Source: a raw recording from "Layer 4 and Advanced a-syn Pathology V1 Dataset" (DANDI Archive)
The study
Alpha-synuclein preformed fibrils, which seed Lewy-like aggregates, were injected into mouse primary visual cortex (V1), and neuronal calcium was imaged there in vivo, in layer 4 at 3-6 months and at an advanced stage of pathology at 11-13 months.

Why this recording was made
It is one of many, not chosen for what it shows, and may be uneventful. It is a spontaneous activity run in live Thy1-jRGECO1a mouse 1229, 12 months after injection; the file does not say whether this mouse got fibrils or was a control. Two-photon imaging of jRGECO1a, a red calcium indicator in excitatory neurons that brightens when they fire; it does not label aggregates. Left: fluorescence, shown in grey with fixed contrast. Right: same field, dF/F against each pixel's 30th percentile in this clip, black 0% to white +40%; fine speckle is noise and embossed edges are tissue motion. Raw frames 141-740 of 3000 (10 Hz), averaged in fours: 150 frames, 0.4 s apart, 0 to 59.6 s. Frames were rigidly aligned and smoothed in space and time, so brief events are blurred. Bleaching is not corrected. Scale and imaging depth are not given; the picture may be rotated or mirrored.

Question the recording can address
What calcium activity, if any, appears in this field during a spontaneous run, where and when?

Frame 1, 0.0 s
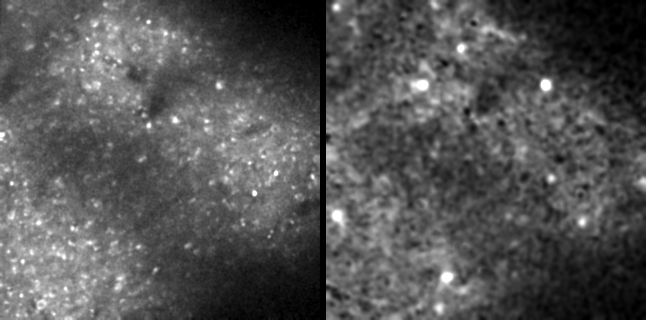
Excitatory neurons of mouse V1 fill this field, with their cell bodies set in a felt of dendrites and axons (neuropil). When a neuron fires, voltage-gated channels admit calcium, which binds jRGECO1a and brightens it. Pumps then clear the calcium; in Thy1-jRGECO1a mice the V1 signal halves within about 0.1 to 0.2 s of the last response peak (PMC6181368), so a spot that stays bright for several of these smoothed steps probably belongs to a neuron that is still spiking. With no stimulus, firing reflects ongoing cortical and thalamic drive and the animal's arousal. The wider study asks whether advanced alpha-synuclein pathology alters such activity, but aggregates are unlabelled and this mouse's treatment is unknown, so one clip cannot answer that.

Right now strong somatic activity is sparse: roughly ten compact, soma-sized spots, scattered through the field, stand well above their surroundings, about half of them at the +40% ceiling. The neuropil is raised by about 14% across the whole of the bright tissue, perhaps from shared input, though unbleached early fluorescence could contribute. A few cells in the resting image look like rings, as expected for an indicator largely excluded from the nucleus. Many smaller bright points lack matching dF/F; some may be indicator accumulated in lysosomes, as reported for jRGECO1a elsewhere (PMC4846379, PMC6181368). The dim bands are probably shadows of overlying vessels, where silence would be hard to judge.

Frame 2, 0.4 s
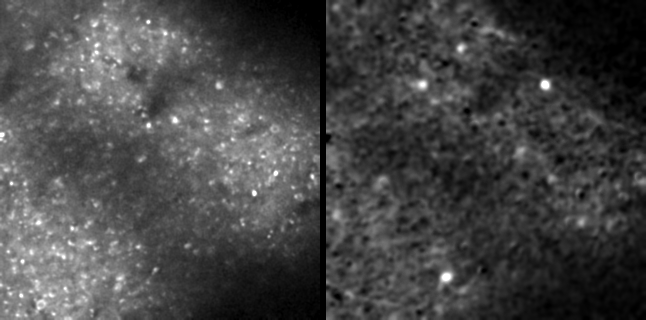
Most of the active neurons are now clearing calcium and few, if any, new ones are joining, so the clip seems to have opened on the tail of an activity bout. The cell near the left edge falls from saturation to a faint spot within 0.4 s. The lower cell of the pair near the bottom and one in the top corner sink almost into the background, which fits jRGECO1a's sub-second decay once spiking stops or slows. Two neurons stay near or above +40%; they probably kept firing or began with a larger calcium load, since any decay above the display ceiling is hidden.

The neuropil dims across the field at the same time, as expected if input shared by many dendrites and axons is subsiding. This drop is too fast for gradual bleaching, making that a poor explanation for most of the earlier elevation, although a small focal shift or blood-volume change could contribute.

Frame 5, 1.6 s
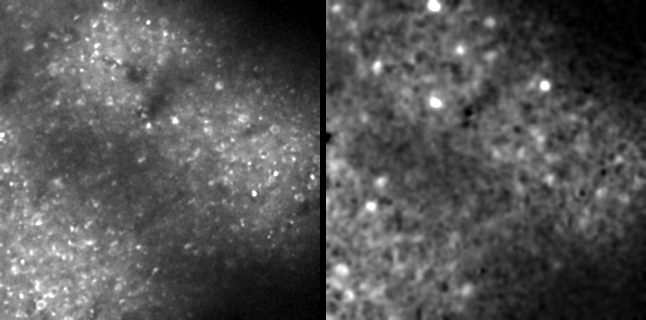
The network has passed through a brief lull and entered a second bout, carried largely by different neurons. Activity bottoms out at 0.8 s, when a cell near the lower left corner is the only clear newcomer. By 1.2 s several more neurons have brightened, including ones at the top edge, beside the central vessel shadow and near the left side, and by 1.6 s others have joined or strengthened. The neuropil rises with them over both steps, suggesting shared synaptic drive from local cortical or thalamic axons that pushes only some cells to spike strongly. A focal shift could add to the diffuse rise, but would not readily explain neighbouring cells moving in opposite directions.

The two bright holdovers now part ways. The one near the bottom fades away by 1.2 s, as expected if its spiking had stopped, whereas the upper right cell dims and then brightens again, so it probably fired again during the new bout.

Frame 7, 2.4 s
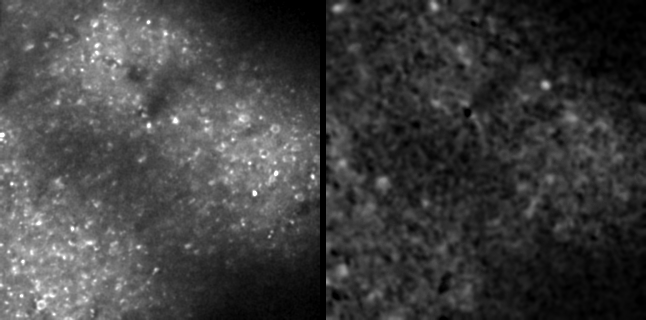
The second bout is ending, so strong shared activity lasted only about a second before the network quietened again. Its neurons leave at different times. By 2.0 s the cell beside the central vessel shadow and the lower cell of a pair near the left side have dimmed sharply, and by 2.4 s both are nearly lost in the background. The pair's upper cell, weaker at 1.6 s, outlasts its neighbour, as do the cells in the lower left and toward the upper right. These probably went on spiking later, because jRGECO1a signals in such mice decay too quickly for a larger calcium load alone to hold them up this long.

The neuropil falls a little by 2.0 s and then steeply by 2.4 s, to about half its 1.6 s level everywhere in the field. This fits withdrawal of shared synaptic input, perhaps as cortical or arousal state fluctuates, though two bouts cannot establish a rhythm. Faint curved streaks near the vessel suggest slight tissue movement, which may affect local contrast but would not explain the cells' staggered decay.

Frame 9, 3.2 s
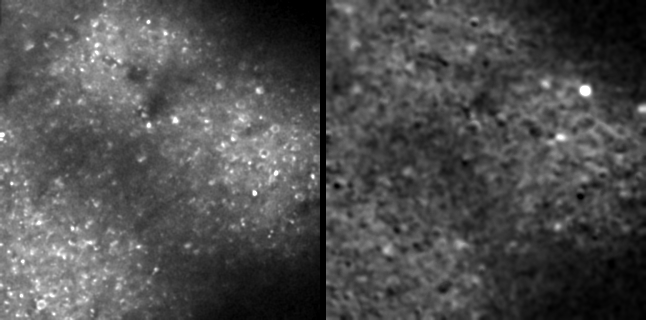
A third bout is starting, this time led by a very few neurons along the right side rather than by many scattered cells. One neuron near the upper right margin of the bright tissue, unremarkable at 2.4 s, already touches the +40% ceiling at its centre by 2.8 s, and by 3.2 s its whole soma is saturated and stands out in the resting image too. So large a rise suggests a burst of spikes, although temporal smoothing blurs its onset. A cell at the right edge brightens over the same steps. The earlier upper right cell dips and starts to recover, and the left and lower left holdovers have faded by 2.8 s.

The neuropil stays low at 2.8 s, then rises broadly by 3.2 s, so the leading neuron was active before the diffuse increase. Renewed shared input is likely, but stronger embossing shows tissue movement that could contribute. That also leaves the small bright spot below the leading cell, with dark neighbours, uncertain.

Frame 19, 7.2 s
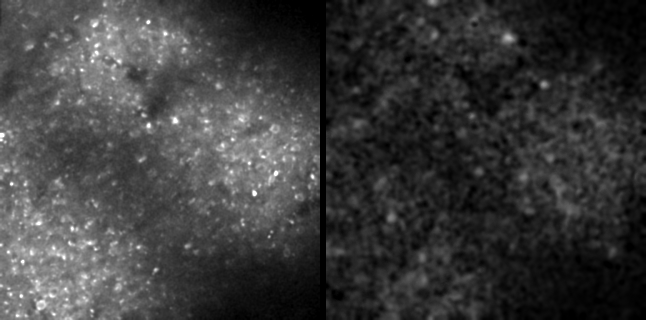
The third bout recruits widely, partly subsides, then gives way to a fourth surge before the network falls into its deepest quiet since the clip began. By 4.0 s the neuropil is raised by about 16% on both sides, and neurons at the left edge, top left corner and lower left have joined. The leading neuron is already fading and is lost by 4.4 s, so early firing did not mean sustained firing.

The left-edge cell and the earlier upper right cell weaken by 5.2 s as the neuropil dips, then brighten again by 6.0 s as it recovers, suggesting repeated spiking under renewed shared drive. Other signals are brief: an elongated one left of the vessel, perhaps a soma with its dendrite, appears by 4.0 s, is strongest at 4.4 to 4.8 s and has largely faded by 5.2 s, while a lower left cluster peaks near 6.4 s.

By 7.2 s both repeaters and the neuropil have dropped sharply, leaving a modestly active cell near the top. Withdrawn synaptic input is the likely cause: the stable bright points keep their contrast as the tissue around them dims, which would not happen if blood or a change in detected light dimmed everything alike.

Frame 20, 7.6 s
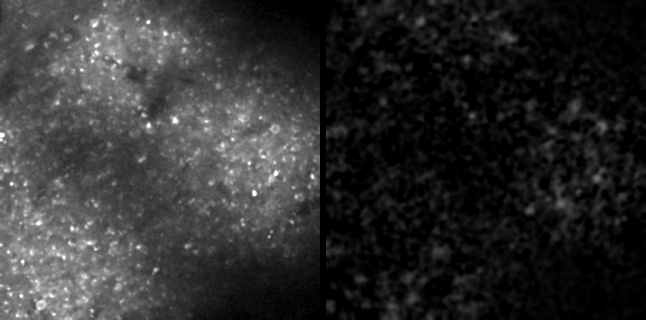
The network sinks further into quiet, with no clear new firing to replace the activity that is ending. The neuron near the top loses most of its signal within 0.4 s and the small active spot toward the upper right disappears, as expected if spiking has stopped and pumps are clearing the last calcium. Faint soma-sized patches on the right barely exceed the noise, so they are weak evidence for firing.

The neuropil falls again across the field, with a slight remainder on the right and at the lower left. Synaptic drive has probably been withdrawn broadly, as in a cortical down-like phase or a change in arousal, though neither is measured here and a small focal shift could add to the fall. Much of the tissue is now at or below its 30th-percentile baseline, where black hides any further drop, so this means low activity relative to this clip, not complete silence. The bright points in the resting image persist, consistent with indicator content that does not follow spiking.

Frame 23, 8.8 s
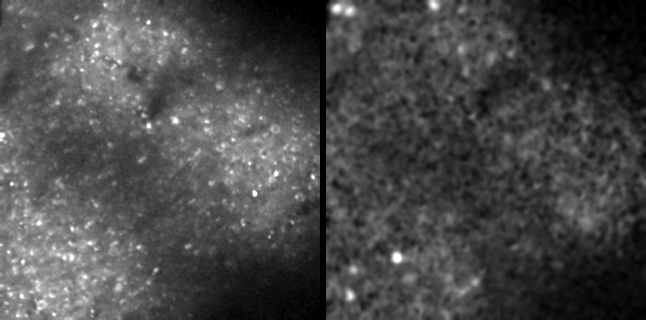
The network reaches its lowest point at 8.0 s and then enters another bout, so the quiet was a pause rather than a lasting shutdown. A lower left neuron is the first to stand out: it is barely detectable at 8.0 s, near the display ceiling by 8.4 s and above it by 8.8 s, suggesting a burst of spikes, although temporal smoothing could place its onset too early. Two adjacent neurons in the top left corner, where cells also joined the third bout, brighten by 8.4 s, and one at the top edge saturates by 8.8 s.

The neuropil starts up in the same step, by about 4%, and reaches about 10% across the field by 8.8 s. Unlike the third bout, therefore, the brightest neurons do not clearly precede the diffuse rise; they probably respond early and strongly to returning input, perhaps because they are more excitable. The right side gains neuropil signal but no comparably bright soma, so its input probably remains largely subthreshold there. The stable bright points do not brighten with the neuropil, which argues against a change in blood volume or detected light as the cause.

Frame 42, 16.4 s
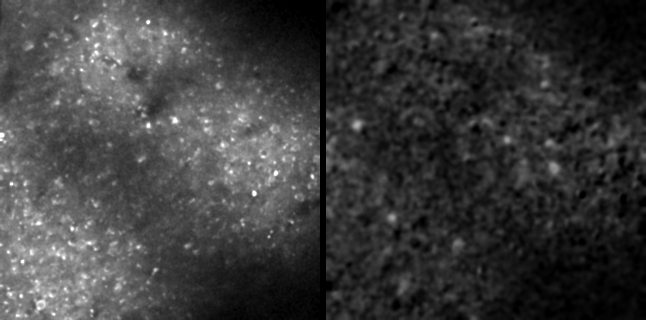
The bout passes from one set of neurons to another, fading slowly before the network is quieter by 16.4 s. The cells that led at 8.8 s have faded by 10.0 s, when a neuron near the bottom saturates and brightens even in the resting image; it stays there for over a second, suggesting a sustained burst of spikes, and is fading by 11.2 s. By then a lower left cluster is bright, and the right side, which earlier had raised neuropil but no comparably bright soma, has several bright neurons and its strongest neuropil signal of this bout, so returning local or thalamic drive probably crossed spike threshold there. Dark spots beside some cells show that tissue motion contributes some contrast.

As the neuropil falls to 14.0 s, one right-of-centre neuron stays at the ceiling from 12.4 s, so strong firing can outlast shared input, and the lower left leader fires again near 13.2 s. A near neighbour active at 11.2 s is undetectable at 12.8 s, then fires again at 15.2 s with a modest neuropil recovery. An upper right cell peaks then too. By 16.4 s only weak somatic signals remain, probably sparse spiking, over a neuropil still raised by about 6%.

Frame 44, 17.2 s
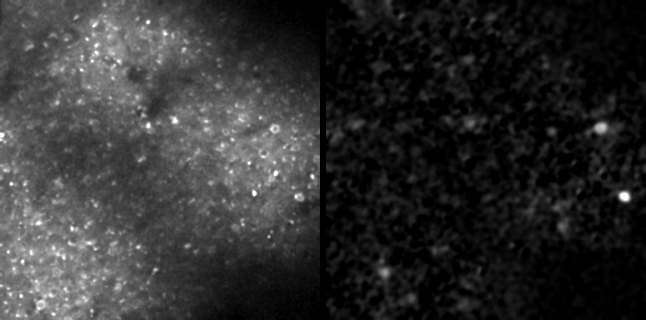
Two neurons on the right side begin firing strongly just as the rest of the network falls quiet, so intense spiking here does not need a field-wide surge of input. The lower one, near the right edge, is absent at 16.4 s, moderate by 16.8 s and above the +40% ceiling by 17.2 s. The upper is at most a faint patch at 16.8 s, then bright. Both stand out as rings in the resting image, with calcium-bound indicator in the cytoplasm around a darker nucleus, which supports somatic spike bursts rather than motion. A weaker lower left cell also appears by 17.2 s.

The residual right-of-centre signals are largely gone by 16.8 s, while the left-side cell holds until then and fades by 17.2 s. Neuropil falls most in the second step, though a focal shift could contribute. These two cells probably receive selective local input or are especially excitable; whether they precede another bout, as earlier leaders did, is not yet clear.

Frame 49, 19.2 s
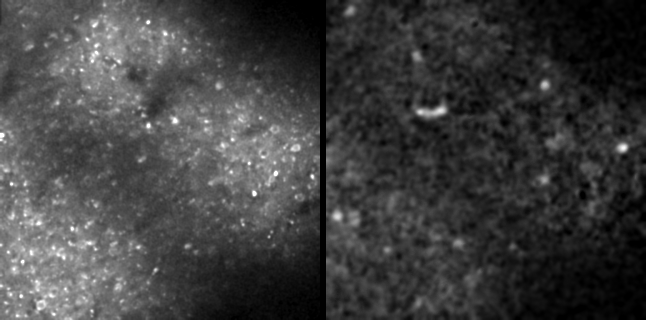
The network drops into near-complete quiet and then re-enters a bout with a different set of neurons. The two right-side cells stay bright to 17.6 s, dim together at 18.0 s as almost the whole field goes to baseline or below, and are gone by 18.4 s. So they fired before the next bout but did not lead into it. Their matched fall suggests spiking stopped in both. The stable bright points keep their contrast through this dip, so it is more likely a withdrawal of calcium activity than a change of focus.

This time the neuropil recovers first, faintly at 18.4 s and across most of the tissue by 18.8 s, when an upper right neuron is the only distinct active soma. By 19.2 s a cell between the two former right-side leaders fires strongly, as do a neighbouring pair near the left edge. Returning shared drive therefore probably recruits these cells, unlike the third bout, which a few neurons led.

A curved, elongated signal left of the vessel, faint at 18.8 s, lies where the elongated signal appeared near 4.4 s and now extends further toward the vessel. Its return to the same place suggests a fixed structure, probably a dendrite, although closely spaced cells could mimic one.

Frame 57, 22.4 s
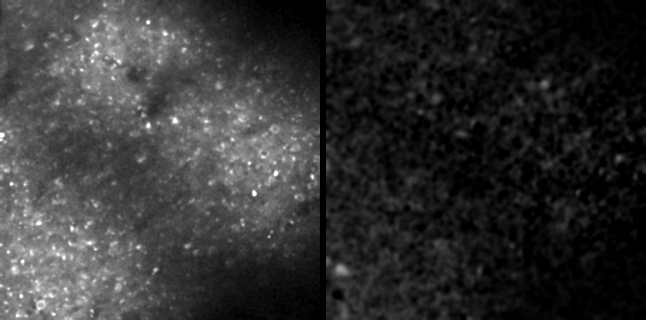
The bout peaks at 19.6 s and its strong firing ends by 20.4 s, after which activity passes through small groups of neurons while shared drive settles at a weak plateau. The saturated right-side cell and the left-edge pair lose their calcium signal together as the neuropil slips from about 8% to 5%, where it stays until 22.0 s. The curved signal left of the vessel brightens in place to 19.6 s and then vanishes, which favours real calcium entry, probably in a dendrite, over tissue movement.

A neuron at the lower right margin, the lower of the two earlier leaders, is saturated by 20.4 s and lost by 21.2 s. A small cell just below the former right-side leader appears at 20.8 s and peaks at 21.2 s, when two left-side cells flash briefly and a top-edge cell is still active. Because the neuropil is flat while they fire, these spikes probably reflect selective input.

By 22.4 s the shared signal has slipped further, to about 3%, yet a lower left neuron, at the site of one that fired in the second bout, has brightened over two steps; whether it leads another bout is open.

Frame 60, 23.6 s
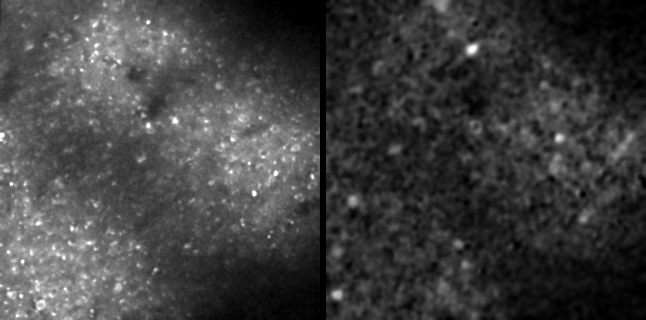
The network enters another bout, but the lower left neuron from 22.4 s does not lead it: that cell fades by 22.8 s and is lost by 23.2 s. A neuron near the top takes over, moderate at 22.8 s and near or above the +40% ceiling for the next two steps, which suggests sustained spiking. A right-side neuron grows from a faint patch to a strong signal by 23.2 s, then dims slightly, while a top-edge cell joins.

The neuropil recovers first on the right, then across much of the field by 23.6 s, when weaker cells appear on the left and near the bottom. Shared drive probably returned unevenly, reaching the right side first or most strongly. An elongated signal near the right edge may be a dendrite. The bright lower left corner spot is uncertain, because it replaces a dark one at an indicator-bright point; a faint ring around another such point also hints at focus change.

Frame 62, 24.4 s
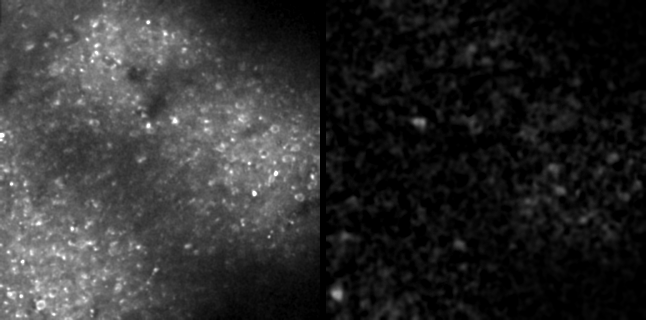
The bout ends in two stages: its neurons hand over firing while shared drive is still present, then the network abruptly quietens. By 24.0 s the top neuron has dimmed and the strong right-side cell is nearly lost, but a cell just below that one strengthens, and one left of the vessel climbs from a faint patch to a bright signal. The neuropil declines only modestly in this step, then collapses across the field by 24.4 s. Synaptic drive has probably been withdrawn, though a focal shift could deepen the drop.

The elongated signal near the right edge concentrates into a soma-sized spot at its lower end at 24.0 s, then vanishes. This favours a neuron with its dendrite, although neighbouring structures could mimic one.

The cell left of the vessel is still active at 24.4 s, so its calcium outlasts the shared input. The lower left corner spot peaks at 24.0 s and fades more slowly than the neuropil, making firing there more plausible, but its indicator-bright location keeps focus change possible.

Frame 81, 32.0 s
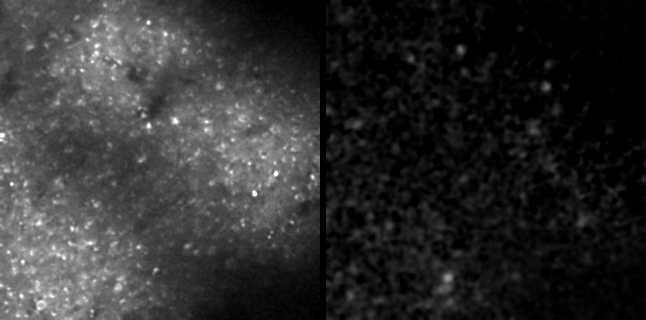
The network fires one more broad bout, falls almost silent, then recovers in weak steps that build to a second shared episode. At 25.6 s the neuropil is raised by about 5% across both sides and many neurons are active, including a lower left group, a bright cell near the bottom and two right of centre; the cell left of the vessel and the lower left corner spot have faded. Shared drive has probably returned, recruiting a new set of cells, then been withdrawn: by 26.8 s nearly every soma and the neuropil are at or below baseline.

Recovery is halting. The neuropil lifts slightly at 27.6 s and a few weak cells appear, but by 28.8 s the field is again at baseline apart from a few isolated cells. A bright right-side neuron with a dimmer neighbour follows by 29.6 s. By 30.8 s that neuron is faint, while one right-of-centre cell from 25.6 s has weakly reappeared. At 31.2 s the neuropil rises across the field to about 4%, nearly matching 25.6 s, and many neurons are modestly active, several near the left edge. Shared drive has therefore probably returned here too, without driving any cell to the ceiling. It wanes by 32.0 s, when bottom, upper right and top neurons remain active.

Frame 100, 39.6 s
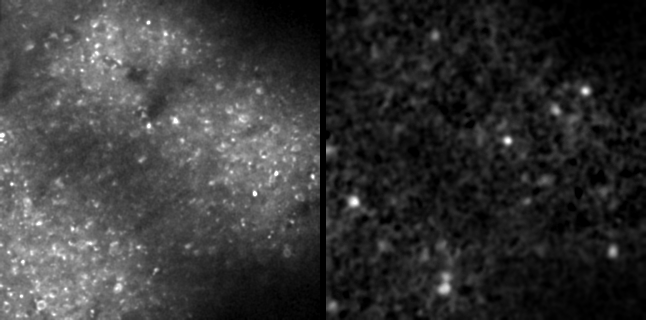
The network falls nearly silent, passes through two weak shared episodes and a deep lull, then rebounds with a largely different set of neurons. As the neuropil sinks to baseline at 33.2 s, the top and upper right neurons from 32.0 s stay active and two cells near the top join. The one beside the central vessel shadow saturates by 33.6 s, before the neuropil lifts at 34.0 s, so a neuron again precedes the diffuse rise. By 34.4 s the upper right cell is near the display ceiling and a lower left neuron fires strongly. The stable bright points also lose contrast around 32.8 s, so tissue movement adds to the contrast here.

By 36.0 s these signals are largely gone. The lower left neuron from 22.4 s saturates at 36.4 to 36.8 s, with a slight neuropil rise, and is fading by 37.2 s. At 38.0 to 38.4 s the lower of the two right-edge leaders from 17.2 s is almost the only strong signal, during the deepest quiet so far. Its firing suggests local input or intrinsic excitability without broad drive.

By 39.6 s neuropil has returned across the field, with bright cells right of centre, upper right, left and lower right. The bottom neuron from 32.0 s reappears beside a brighter neighbour, which had fired strongly at 10.0 s and was active by 38.8 s, ahead of the neuropil. The recovery shows that bleaching did not cause the silence.

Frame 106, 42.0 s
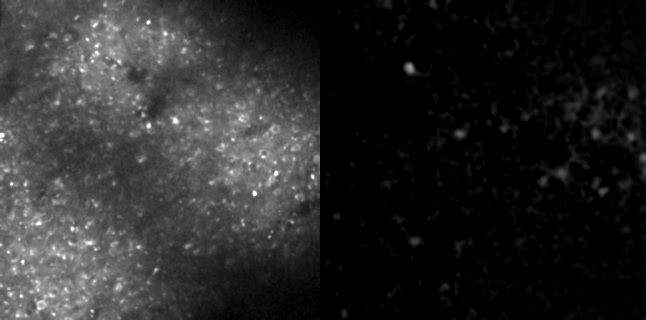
The network winds down its bout over about two seconds, then splits: the left side falls to baseline or below while the right keeps weak shared activity. Firing is first handed between neurons. By 40.0 s the left-side and right-of-centre leaders have dimmed, while a cell just above the bottom pair and an elongated one right of centre brighten. The bottom pair separates too: its lower cell is lost by 40.4 s, whereas the upper lingers to 40.8 s, probably through later spiking.

Neuropil declines gradually to 41.2 s, suggesting that shared drive tapers rather than being cut off. A right-edge cell fires briefly around 40.8 s. By 41.6 s a neuron near the top fires strongly without a broad rise in neuropil, and remains active at 42.0 s.

Upper right neuropil recovers slightly by 41.6 s and persists at 42.0 s, with several weak cells, as the left darkens. Regionally biased input is likely, although a tilting focal plane could produce a similar split.

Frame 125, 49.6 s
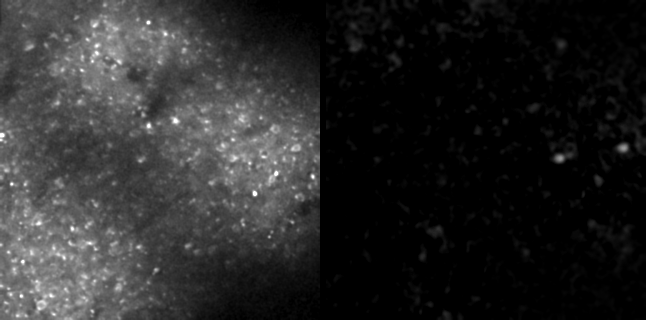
The network falls silent, then shared drive returns in weaker pulses that favour different regions, while single neurons still fire strongly. Almost everything is below baseline at 42.4 s. By 43.2 s the neuropil bias has reversed from 42.0 s: the left side, especially the lower left, is raised and the right is only faintly so. It subsides by 44.4 s, lasting longest at the lower left. At 46.0 s the strongest of these pulses, about 5% on the right but only 1% at the lower left, arrives with a saturated neuron right of centre. Regional cortical or thalamic inputs may be waxing separately, although a tilting focal plane could look similar.

A neuron near the right edge, the one that fired at 19.2 s between the two earlier leaders, brightens by 42.8 s, before the neuropil rises, exceeds the display ceiling at 43.2 s, and is lost by 44.4 s. It fires again at 49.6 s beside a newly active right-side cell. Its repeated firing ahead of, or without, local neuropil rise fits intrinsic excitability or selective input.

By 47.6 s the upper right neuron that led the third bout fires again. At 48.8 s the field is nearly silent, yet a right-side neuron seen at 47.2 s is bright once more, then fades by 49.6 s as neuropil faintly recovers along the top and right.

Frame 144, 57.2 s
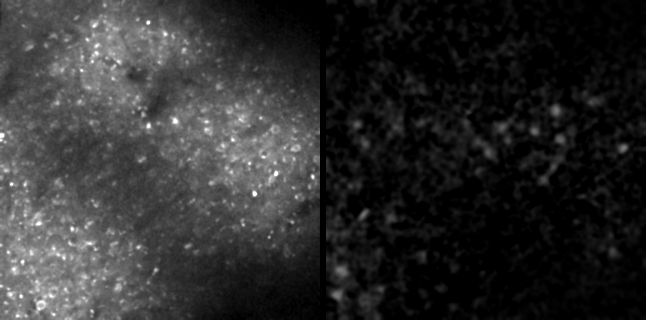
The network gives a brief pulse, a weak left-sided episode and another near-silence, then rebuilds shared activity with many modestly active neurons rather than a few intense ones. At 50.0 s the neuropil lifts slightly across the field while the right-edge neuron from 49.6 s and its neighbour brighten. At 50.8 s a bottom neuron is the clearest active cell. By 51.6 s neuropil is patchily raised, mainly at the lower left, while an upper right neuron and one left of the vessel fire outside that region. The image is least sharp then and the stable bright points lose some contrast, so tissue movement may shape this pattern. At 52.8 s a neuron near the top fires against a nearly dark field, and by 53.6 s almost everything is at or below baseline except two right-side cells, one at the very edge.

Neuropil returns weakly by 54.8 s, mainly on the right and toward the top, and different neurons are active at 54.8 and 56.0 s. By 57.2 s it spans the middle of the field and the lower left, with a weakly active group right of centre. Shared drive has probably returned, mostly subthreshold or driving only few spikes per cell, though uncorrected bleaching may make late signals look smaller.

The right-edge neuron of 43.2 and 50.0 s is active again, supporting its repeated recruitment, this time alongside shared input.

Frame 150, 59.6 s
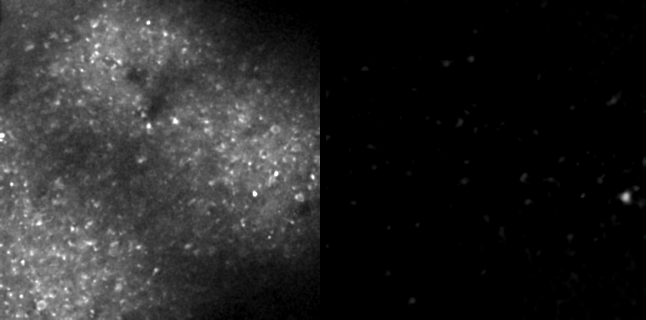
The network loses its shared activity within about a second, and the clip ends in quiet with one neuron near the right edge firing strongly. At 57.6 s neuropil fades first in the lower middle and on the right, while lower left cells and the right-edge neuron from 57.2 s stay active. By 58.0 s nearly all fall to baseline or below, and by 58.4 s only a weak cell below that neuron remains. Synaptic drive has probably been withdrawn; bleaching is too slow to cause this drop but may deepen the late darkness. The stable bright points keep their contrast, so a large focus change is unlikely.

Faint specks return by 59.2 s without a clear neuropil recovery. The lower cell stays weak, then jumps by 59.6 s and stands out as a ring in the resting image too. It is the same neuron that fired in the lulls at 17.2 and 38.0 s, and after the bout at 20.4 s, so it repeatedly fires when its neighbours are quiet, suggesting selective input or intrinsic excitability. Across the minute, brief shared bouts recruit changing sets of neurons, while a few cells fire strongly outside them.

